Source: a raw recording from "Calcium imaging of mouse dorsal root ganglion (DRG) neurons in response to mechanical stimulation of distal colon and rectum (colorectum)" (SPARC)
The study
The authors image mouse dorsal root ganglia (T12 to S1), kept alive ex vivo and still connected to the colorectum, to find which sensory neurons respond to mechanical and chemical stimulation of the gut and in which ganglia they lie.

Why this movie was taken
It is one of many recordings in a survey of ganglia and stimuli, not chosen for what it shows. It films an L2 ganglion of mouse 20200826 (zymosan group; sex and age not given). VGLUT2 neurons express GCaMP6f (brighter when calcium rises); widefield. The stimulus, read from the file name, is probably graded colorectal distension (15 to 60 mmHg); onset times are not recorded. Left: fluorescence, reduced in size. Right: the same field aligned, each spot's rise over baseline relative to its surroundings (black none, white 8%), lightly smoothed; it hides field-wide changes, and movement, focus shifts or debris can light it up. One frame in 7 of 1225 was kept (175), so brief events can be missed. No time stamps (complete recordings in this series last about 30 to 35 s); scale unknown.

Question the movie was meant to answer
Do any neurons in this ganglion change their calcium signal during the probable distension, and if so, which, when and for how long?

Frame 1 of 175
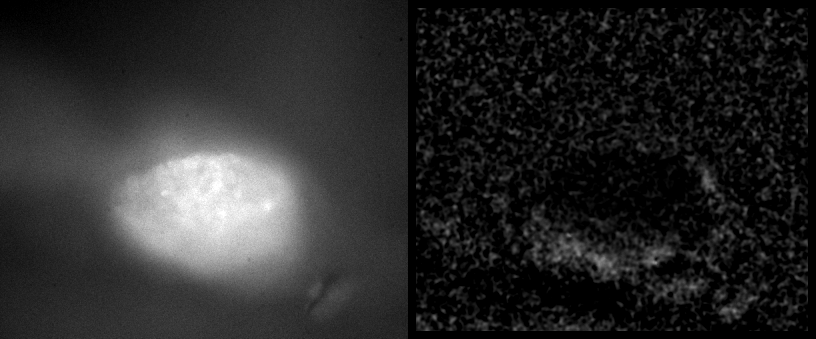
The L2 dorsal root ganglion is a packed cluster of sensory cell bodies, still wired to the colorectum and so able to report what the gut wall feels. Each neuron is pseudounipolar: one branch of its axon runs to the periphery, the other normally enters the spinal cord. Stretch of the gut opens mechanically gated channels in the endings, and when spikes invade the soma, calcium enters through voltage-gated channels and GCaMP6f brightens. Most DRG neurons express VGLUT2, so the reporter should label much of the ganglion, but from other work only a small minority at this level innervate the colon, via the lumbar splanchnic nerve. The probable distension, 15 to 60 mmHg, would span gentle to noxious pressures, and zymosan is known to sensitise such afferents.

At the moment the ganglion looks to be at rest. It glows as a compact oval with a few brighter somata, which may hold more GCaMP or more resting calcium, or lie nearer focus; brightness alone does not show firing. The rise map has no discrete, soma-sized spot, only a diffuse band along the ganglion's lower flank and a streak at its margin. Such edge-following signal fits slight tissue movement or a focus difference better than neurons firing.

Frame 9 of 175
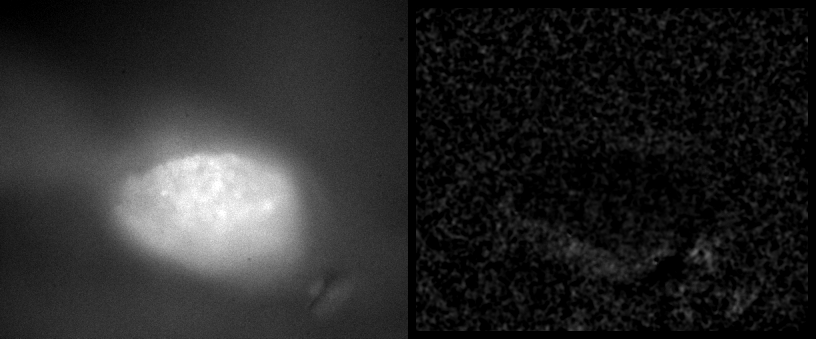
The neurons still look quiet, and what changes is the position or focus of the ganglion as a whole. It sits still until about frame 6, then over frames 7 to 9 it moves slightly toward the nerve, by less than half a percent of its length, and its lower flank dims by about 4%. The rise along the far margin, away from the nerve, collapses in the same frames, roughly 0.4 to 0.6 s if the recording lasted about 35 s, leaving a faint trace on the flank. No soma-sized spot rises inside the ganglion, and its brighter somata keep their relative brightness.

Signal that follows the ganglion's outline and fades along a whole edge fits a small shift, and supports the earlier reading. Firing neurons should instead light up as separate cell bodies, each with a fast rise and a slower decay as calcium is cleared. The shift could come from fluid flow or from the gut tugging the attached nerve as it fills; these frames alone cannot tell which. Which of the two positions is rest is also unknown. A weak response in a deep, blurred soma could still be missed.

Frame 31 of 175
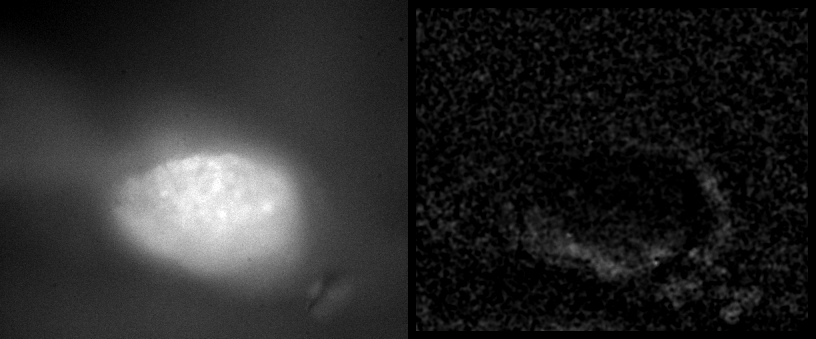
The ganglion stays almost motionless in the position it took at frame 9, and its neurons give no sign of firing. From about frame 12 to frame 30, some 3.6 s if the recording lasted 35 s, the somata hold their place to within a small fraction of a percent of the ganglion's length, and the lower flank keeps a steady brightness. The faint rise along the far margin, seen at frame 13 and nearly gone at 20, is too weak to count as a separate movement.

Only at the end does the system change. At frames 30 to 31 the far-margin rim and lower-flank band strengthen together, and the debris-like object outside the ganglion lights up and begins to move. Such shared change points to movement or refocusing, not calcium entering somata.

Inside the ganglion no soma-sized spot rises. The few specks on the lower flank look smaller than the resolved somata and stay put, without a rise and decay. A hold that starts and ends within a few frames could be the gut being filled and released, but fluid flow would do the same. If distension has begun, no resolved afferent has been recruited; L2 may also hold few colonic neurons.

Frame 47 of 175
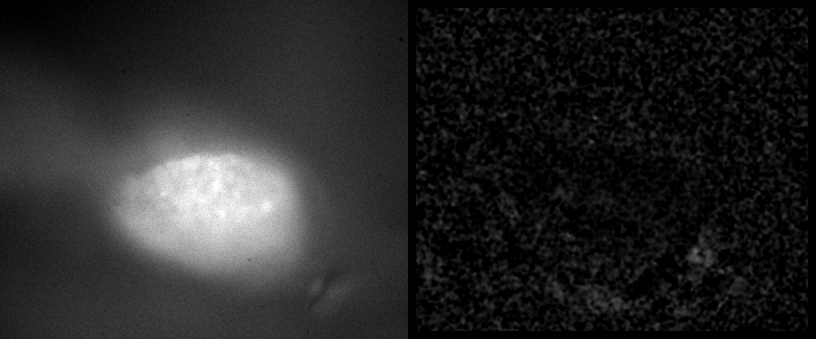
The ganglion goes back to its opening state for a little over a second and a half, then moves off again, and its neurons show no convincing calcium response. The lower-flank band and far-margin rim that returned at frames 31 to 33 last to frame 40. At frame 41 the lower flank dims by about 3% in one kept frame, 0.2 s if the recording lasted 35 s, and the rim is almost gone by 47 as the somata creep toward the nerve. The change falls 32 kept frames after the similar one at frame 9, so the same event has probably happened twice. The signal beside the outside debris falls with it. Such a shared decline fits movement, not separate somata clearing calcium at their own rates. The bright-dark speck on the flank coincides with a tiny dark fleck in the raw image that stays fixed while the tissue moves, so it is dust, not a cell.

One patch behaves differently: at the blurred lower corner away from the nerve, a diffuse spot becomes clearer from frame 42 and outlasts the rim. An out-of-focus soma could do this, but so could residual motion at the edge, and a speck was already there earlier.

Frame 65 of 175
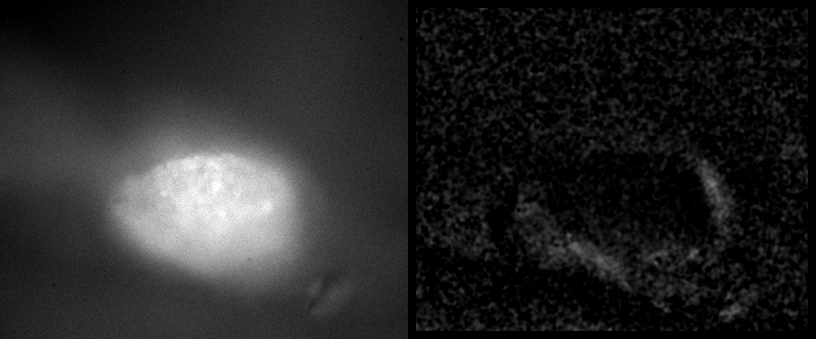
The ganglion keeps the position it took at frame 41, creeping slightly toward the nerve, and lets go at frame 65; none of its neurons shows a convincing calcium response. The far-margin rim brightens slowly from about frame 56 during the creep. The lower-flank band and outside debris then change abruptly at frame 65, as the flank brightens by about 4% and the somata step back. A dark strip just inside the bright margin fits a displaced edge rather than calcium in a row of somata.

This hold lasted 24 kept frames, about 4.8 s if the recording lasted 35 s, and so did the one from frame 9 to 32; about 8 frames of rest lay between them. In a similar ex vivo preparation, colorectal distension was given as 15, 30, 45 and 60 mmHg steps of 5 s each (PMC6513768). A second recording of this ganglion also shifts close to frames 8, 32, 40 and 65. The holds are therefore probably the first two pressure steps, tugging the ganglion slightly, though no pressure trace confirms it.

The corner patch looks like a small ring with a dark centre by frames 50 to 56, then fades as the tissue moves. That suits out-of-focus dust better than a deep neuron.

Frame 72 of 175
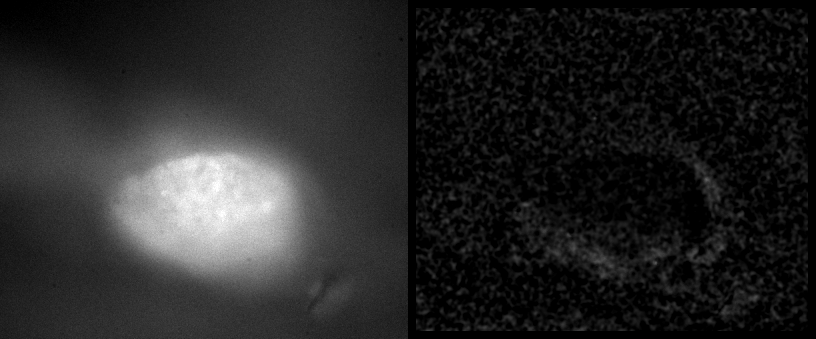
The ganglion rests, in nearly the state it held at frames 33 to 40, and its neurons show no calcium response. From frame 65 to 72, about 1.6 s if the recording lasted 35 s, the somata stay in place and the lower flank keeps its brightness. The bright far margin and lower-flank band therefore mark the resting position, not a displaced one. Their dimming at frame 72 is not yet a movement of the tissue: the somata have not shifted, and the rise map blends neighbouring frames, so it may be anticipating the next one.

A small patch at the lower corner away from the nerve, near the earlier ring, lingers more than the rim at frame 72. It shows no onset of its own, so residual edge motion or dust remains the likelier cause.

This pause matches the earlier one of about 8 frames. If the holds are pressure steps with the gut released between them, the next should begin about now. An afferent with ongoing activity could go quiet here as stretch is relieved, but no soma dims on its own either.

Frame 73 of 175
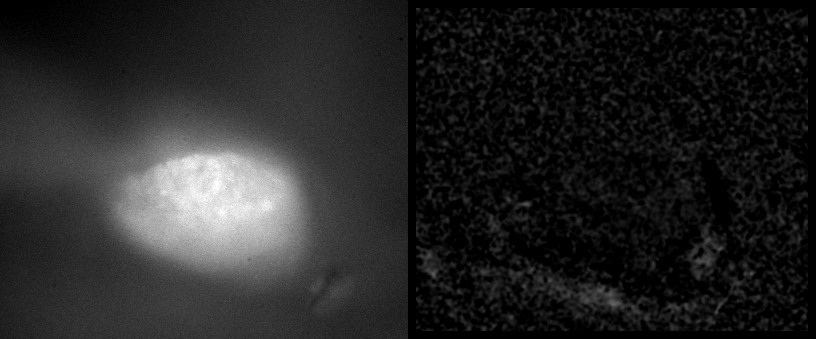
The ganglion is jolted again, on the schedule of the two earlier holds but harder, which suggests that a third and stronger step of gut distension has begun. Within one kept frame, about 0.2 s if the recording lasted 35 s, the somata shift together toward the upper margin by about half a percent of the ganglion's length and the lower flank dims by about 8%, against 3 to 4% before. The jolt comes 32 kept frames after the one at frame 41. The far margin turns from a bright rim into a dark strip, and a diffuse band appears in the blurred glow beyond the lower flank. Calcium extrusion from neurons would not do this.

The debris beside the ganglion moves several times farther than the somata. A rigid shift of the stage would move both equally, so the tissue is tilting or deforming, as it might if pulled through the nerve.

A broad patch brightens at the lower corner away from the nerve. It grows in the same step and has no clear soma outline, so displacement explains it better than firing, though a hidden calcium rise cannot be excluded. The resolved somata show no discrete response.

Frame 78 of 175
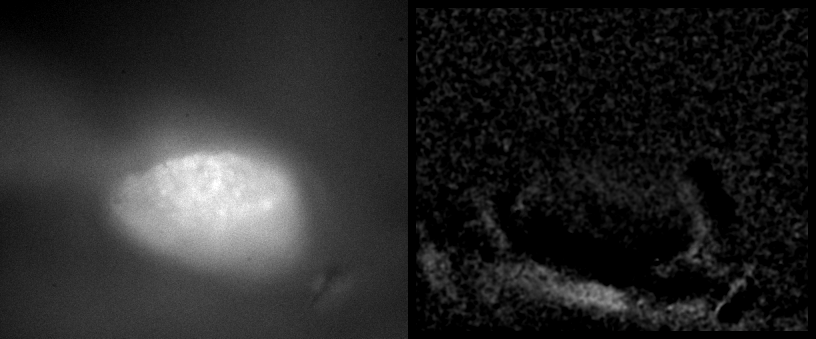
The ganglion is pulled further into its new position and stays there, and its neurons still show no discrete calcium response. The change is steepest in the first step, about 0.2 s if the recording lasted 35 s, when the lower flank darkens inside while the glow beyond it brightens. The pattern then roughly holds and strengthens again at frame 78. The somata lie slightly nearer the upper margin, by under 1% of the ganglion's length, with very little sideways shift, while the lower half dims and blurs. A bright strip just outside the nerve-side end and the paired signs at the far margin therefore reflect tilt or refocusing as much as a slide.

The debris beside the ganglion moves about four times as far, which also argues against a simple shift of the stage. The corner patch I kept as a possible deep neuron stretches into the inner far-margin band, which weakens that reading. A faint, broad rise over the upper ganglion has no soma outlines, so focus or relative scaling probably explains it. A sustained pull through the nerve during a pressure step fits best, although the movement itself does not show what is pulling.

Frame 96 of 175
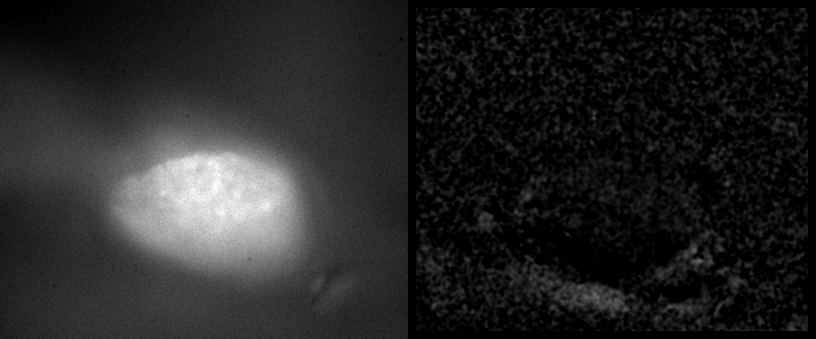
The ganglion is drawn slightly further until about frame 80, holds to frame 85, then eases partway back, and its neurons still show no discrete calcium response. The somata reach about 1% of the ganglion's length from rest, then recover roughly half of that by frame 90 and stay there to 96. The glow beyond the lower flank and the paired bands at the far margin weaken and steady on the same course. The whole interval would last about 3.6 s if the recording lasted 35 s. Compared with the sudden jolt at frame 73, this gradual, incomplete return suggests tissue creeping back while the pull lasts, or the gut wall accommodating to a held pressure; slow focus drift would look similar.

The faint rise over the upper ganglion fades with the edges and never resolves into somata, which supports a focus or scaling effect. The lower-corner patch outlasts most of the far-margin band, as it did around frame 47, so a deep active neuron cannot be excluded. Without an onset independent of the movement, though, residual displacement remains likelier. If the gut was stretched here, no resolved neuron visibly reported it.

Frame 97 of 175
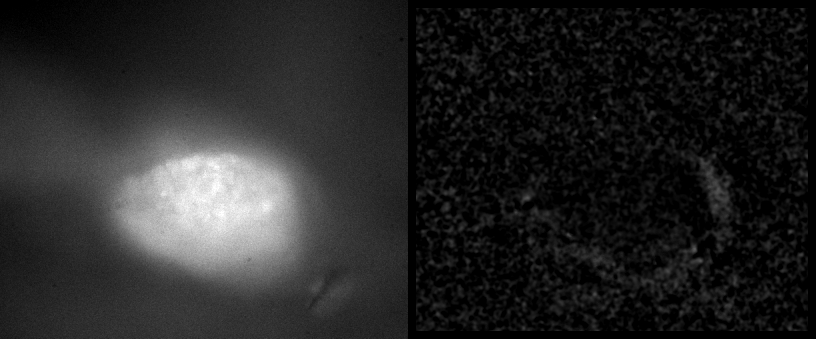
The ganglion snaps back, ending the displacement that began at frame 73, and its neurons still show no discrete calcium response. Within one kept frame, about 0.2 s if the recording lasted 35 s, the lower flank regains about 11% of its brightness, the glow beyond it disappears and a faint band returns just inside. The rim along the far margin reappears too, close to the resting pattern. The slow creep in the last note was therefore only part of the return. A fast start, a hold of 24 kept frames and a fast release repeat the timing of the two earlier, smaller holds. This fits a third 5 s pressure step applied to the gut and then let go, although no pressure trace confirms it.

The diffuse lower-corner patch mostly collapses in the same step, leaving two small specks where they were before. They look too fine for a blurred, deep soma, and calcium would normally clear more slowly, so the case for an active neuron there weakens further.

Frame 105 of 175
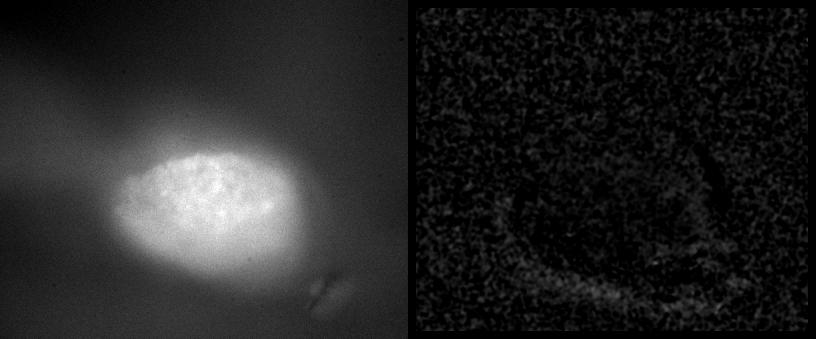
The ganglion rests between two holds, and no neuron shows a discrete calcium response. From frame 98 to 105, about 1.6 s if the recording lasted 35 s, the somata stay at their resting place and the lower flank keeps its brightness. The far-margin rim and lower-flank band strengthen together by frame 98 and last to 104. At frame 105 the map shows the rim turning dark, but the somata have not yet moved; the map blends neighbouring frames, so a new jolt is imminent rather than under way. The diffuse corner patch fades with the band, leaving a fine bright-dark speck, which is dust.

The shifts away from rest have so far come at about frames 9, 41 and 73, each held for 24 kept frames and followed by about 8 of rest. Such timing fits the 5 s steps used for graded distension in a similar preparation (PMC6513768). The growing size of the pull also fits rising pressure better than a pump, which should tug equally each time, or spontaneous colon contractions, which would rarely keep such time. A fourth step would be due about now.

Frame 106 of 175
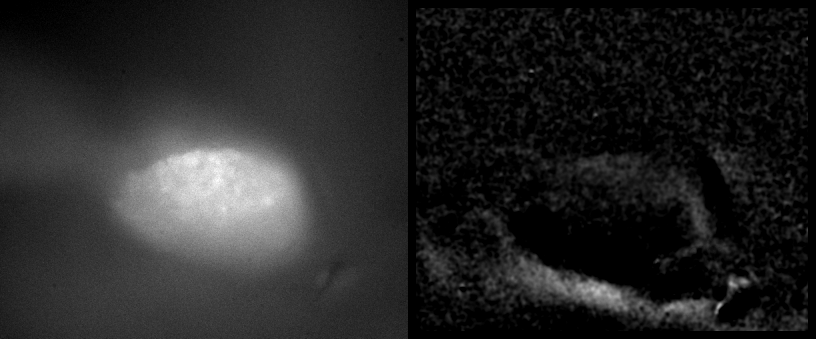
The ganglion is thrown into the largest displacement so far, probably the start of the fourth and strongest pressure step, and its neurons still show no discrete calcium response. Within one kept frame, about 0.2 s if the recording lasted 35 s, the same somata keep their arrangement but shift together toward the upper margin by about 2.5% of the ganglion's length. The lower half blurs, its flank dims by more than a quarter, and its glow spreads outward. The rise map repeats the frame 78 pattern: a strong band beyond the lower flank, a dark far margin brighter inside, and a faint broad rise over the upper ganglion. This looks like a shift with tilt or refocusing, about three times larger than the maximum at the third hold.

One soma near the upper margin stands out more clearly, but it has no separate spot in the map, so sharper focus explains it better than calcium entry. The jolt comes 33 kept frames after the last one, and a second recording of this ganglion is jolted at the same frame. That shared timing favours an imposed stimulus over a chance disturbance, but the pressure itself is not recorded.

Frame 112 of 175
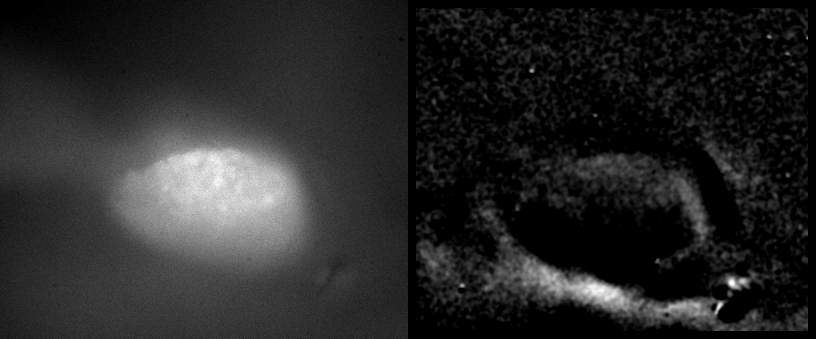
The ganglion rebounds briefly after the jolt, then creeps further into its displaced position, and its neurons still show no discrete calcium response. At frame 107 the somata spring back by about a third of the jolt. From there to frame 112, about 1 s if the recording lasted 35 s, they move steadily toward the upper margin again, ending slightly beyond the first jolt, nearly 3% of the ganglion's length from rest. The band beyond the lower flank, the dark far margin and the brighter strip inside it strengthen as they go. The debris outside moves more than twice as far, so the pull or tilt is not confined to neurons. A fast shift with recoil and then slow creep fits soft tissue yielding under a sustained pull, though focus drift could add to it.

The rise over the upper ganglion also strengthens slightly, yet stays a continuous sheet with no soma outlines. Colonic afferents should be a scattered minority here, so a sheet fits refocusing better than recruitment, although a weak response beneath it could be hidden. A fine speck near the nerve-side end becomes clearer from about frame 109, but it is much smaller than a soma and is probably dust or residual edge motion.

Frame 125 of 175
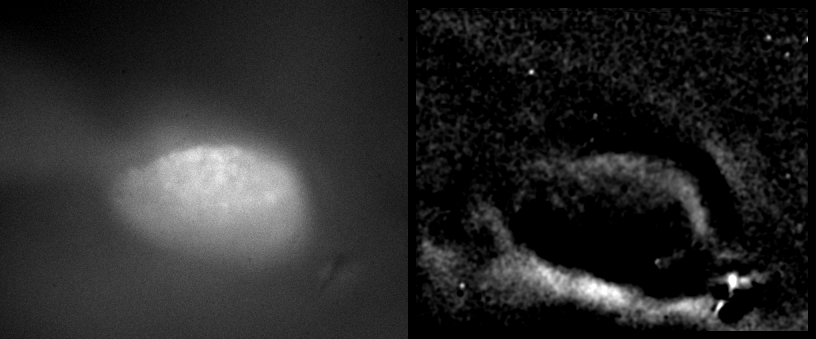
The ganglion stays displaced but is pulled about within the hold, and its neurons still show no discrete calcium response. The somata lurch toward the upper margin around frame 115, to about 4.5% of the ganglion's length from rest, ease back to little more than 2% by frame 119, then are drawn out past 4% again by 125. The interval would last about 2.6 s if the recording lasted 35 s. The glow beyond the lower flank and the strip inside the far margin follow the same course.

The pull is thus not a simple creep under constant load. At the same stage of the previous hold, around frames 87 to 96, the ganglion was already easing back. A distended colon that contracts against the held pressure would give such waves, but so would an unsteady fluid column or slow focus drift; the frames do not show the gut.

The sheet over the upper ganglion weakens and recovers with the edges, narrowing toward the upper margin when displacement is strongest. Independently firing somata would not track the tissue's position this closely.

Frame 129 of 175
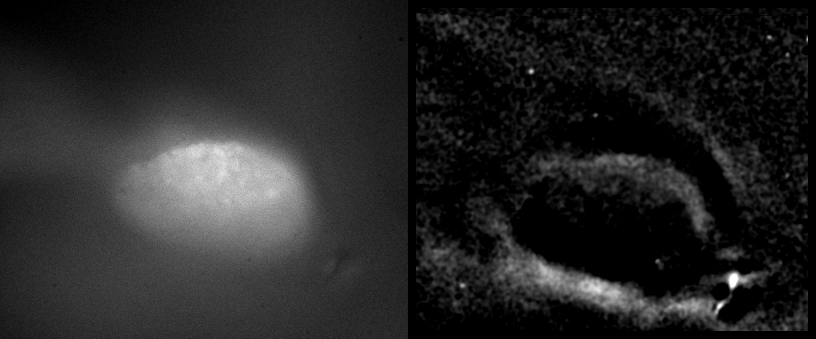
The ganglion is still being drawn further out, reaching its greatest displacement at frame 129, and its neurons show no discrete calcium response. From frame 125 to 129, about 0.8 s if the recording lasted 35 s, the somata move together from about 4.5% to 7% of the ganglion's length from rest, toward the upper margin and slightly away from the nerve, while the lower half dims and blurs further. The debris outside moves nearly twice as far. The rise map looks weaker in the last step, but the somata have not begun to return; the map blends neighbouring frames, so it may be anticipating a release.

The hold has now lasted 24 kept frames, as long as each of the three before it. If these are timed pressure steps, the gut should be released next.

The sheet over the upper ganglion looks slightly mottled at frames 127 and 128, and the upper margin sharpens, but no patch persists as a separate cell body. At this extreme a weak neuronal response would be hardest to tell from motion.

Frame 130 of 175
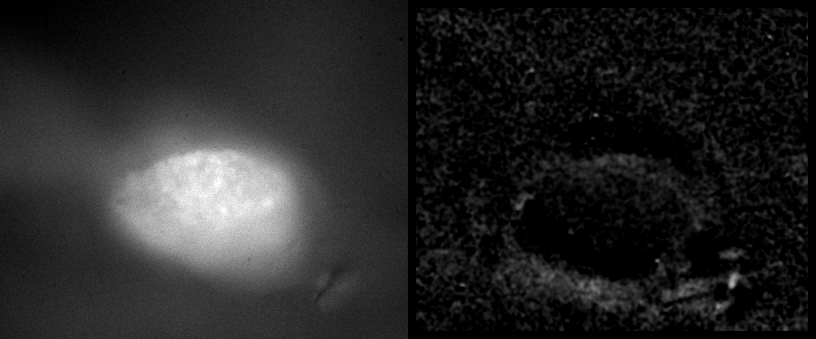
The ganglion springs back, releasing most of the displacement it had held since frame 106, and its neurons still show no discrete calcium response. Within one kept frame, about 0.2 s if the recording lasted 35 s, the somata keep their arrangement but move together toward the lower flank, covering about two thirds of the way to rest, and many sharpen as the lower half brightens. One soma in the middle of the ganglion becomes distinct, but a faint version was already there and it has no spot in the rise map, so refocusing explains it better than calcium entry. A uniform rise across all neurons would be hidden in the map, but the raw glow of the upper ganglion fell during this hold and only recovers now, as focus would make it.

The release comes 24 kept frames after the jolt, the same hold as in the three earlier shifts. The outside debris shifts and sharpens too, so the whole preparation is let go. This fits the end of a fourth, strongest pressure step, with the gut probably no longer pulling on the nerve. No pressure trace confirms it.

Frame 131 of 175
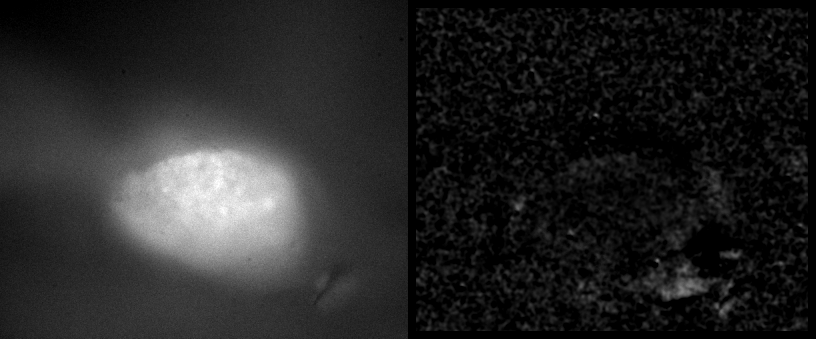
The ganglion has been released but has not fully regained its resting place, and its neurons still show no discrete calcium response. Most of the return took place in the previous step; in this one, about 0.2 s if the recording lasted 35 s, the somata creep only a little further and remain nearly 2% of the ganglion's length from rest. The glow beyond the lower flank and the dark zone inside it, still in the map at frame 130 partly because it blends neighbouring frames, largely vanish. The interior is now evenly mottled near noise level, with no patch the size of a soma. The one fine speck there was already present and has a dark partner, so it is dust against shifted tissue.

What rises is a patch between the lower corner and the outside debris. A streak already lay there, and the patch has a straight lower border along the debris, so displaced debris or edge glow explains it better than a deep neuron. Incomplete recoil after the largest pull would fit tissue that has yielded or slipped. Neurons driven by the stretch might keep firing briefly after it ends, but none does so visibly.

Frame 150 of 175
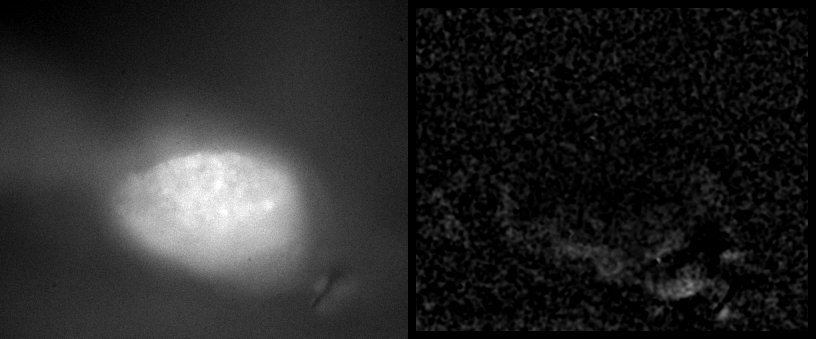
The ganglion stays a little displaced and creeps slowly back, and its neurons still show no convincing calcium response. After the release, the far-margin rim persists faintly to frame 141 and is largely gone by 144, while the lower-flank band strengthens gradually. The somata make one small sideways shift around frame 138 and by 150 lie about 1.5% of the ganglion's length from rest. Over these roughly 3.8 s, if the recording lasted 35 s, no jolt follows. A fifth hold would have been due near frame 138, so the series appears to end at four. Four timed shifts, the last two successively larger, are what 15 to 60 mmHg steps would give; a pump running throughout should have continued.

A vague rounded patch stands out in the flank band by frames 147 to 150. It is broader than the resolved somata and rises with the band, so a blurred active neuron is possible but unproven. The patch beside the debris lasts throughout next to a dark zone, as a shifted edge would.

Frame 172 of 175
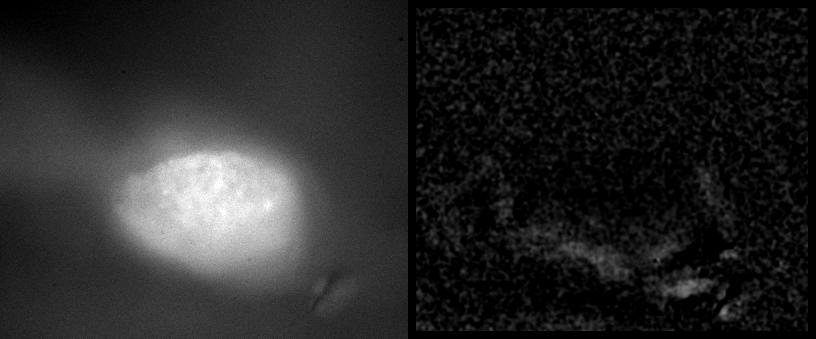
The ganglion drifts slowly without another jolt, and its neurons still show no discrete calcium response. Over about 4.4 s, if the recording lasted 35 s, the lower-flank band becomes more continuous and the far-margin rim returns, clear at frame 161, weaker at 168 and plain again at 172. The fine speck near the lower corner turns from bright-dark to mainly dark around frame 161, so tissue or focus is creeping relative to the dust.

The rounded patch I kept as a possible blurred neuron stands out to frame 157, then merges into the band without its own decay, which weakens that reading.

More than 40 kept frames have passed since the release, longer than a full cycle of hold and rest, and the ganglion still lies about 1.3% of its length from where it began. The pulls have therefore stopped, and the largest one left a lasting offset, perhaps because tissue slipped or yielded. If the four holds were pressure steps, this is the period after the stimulus, and no resolved neuron shows a delayed discharge.

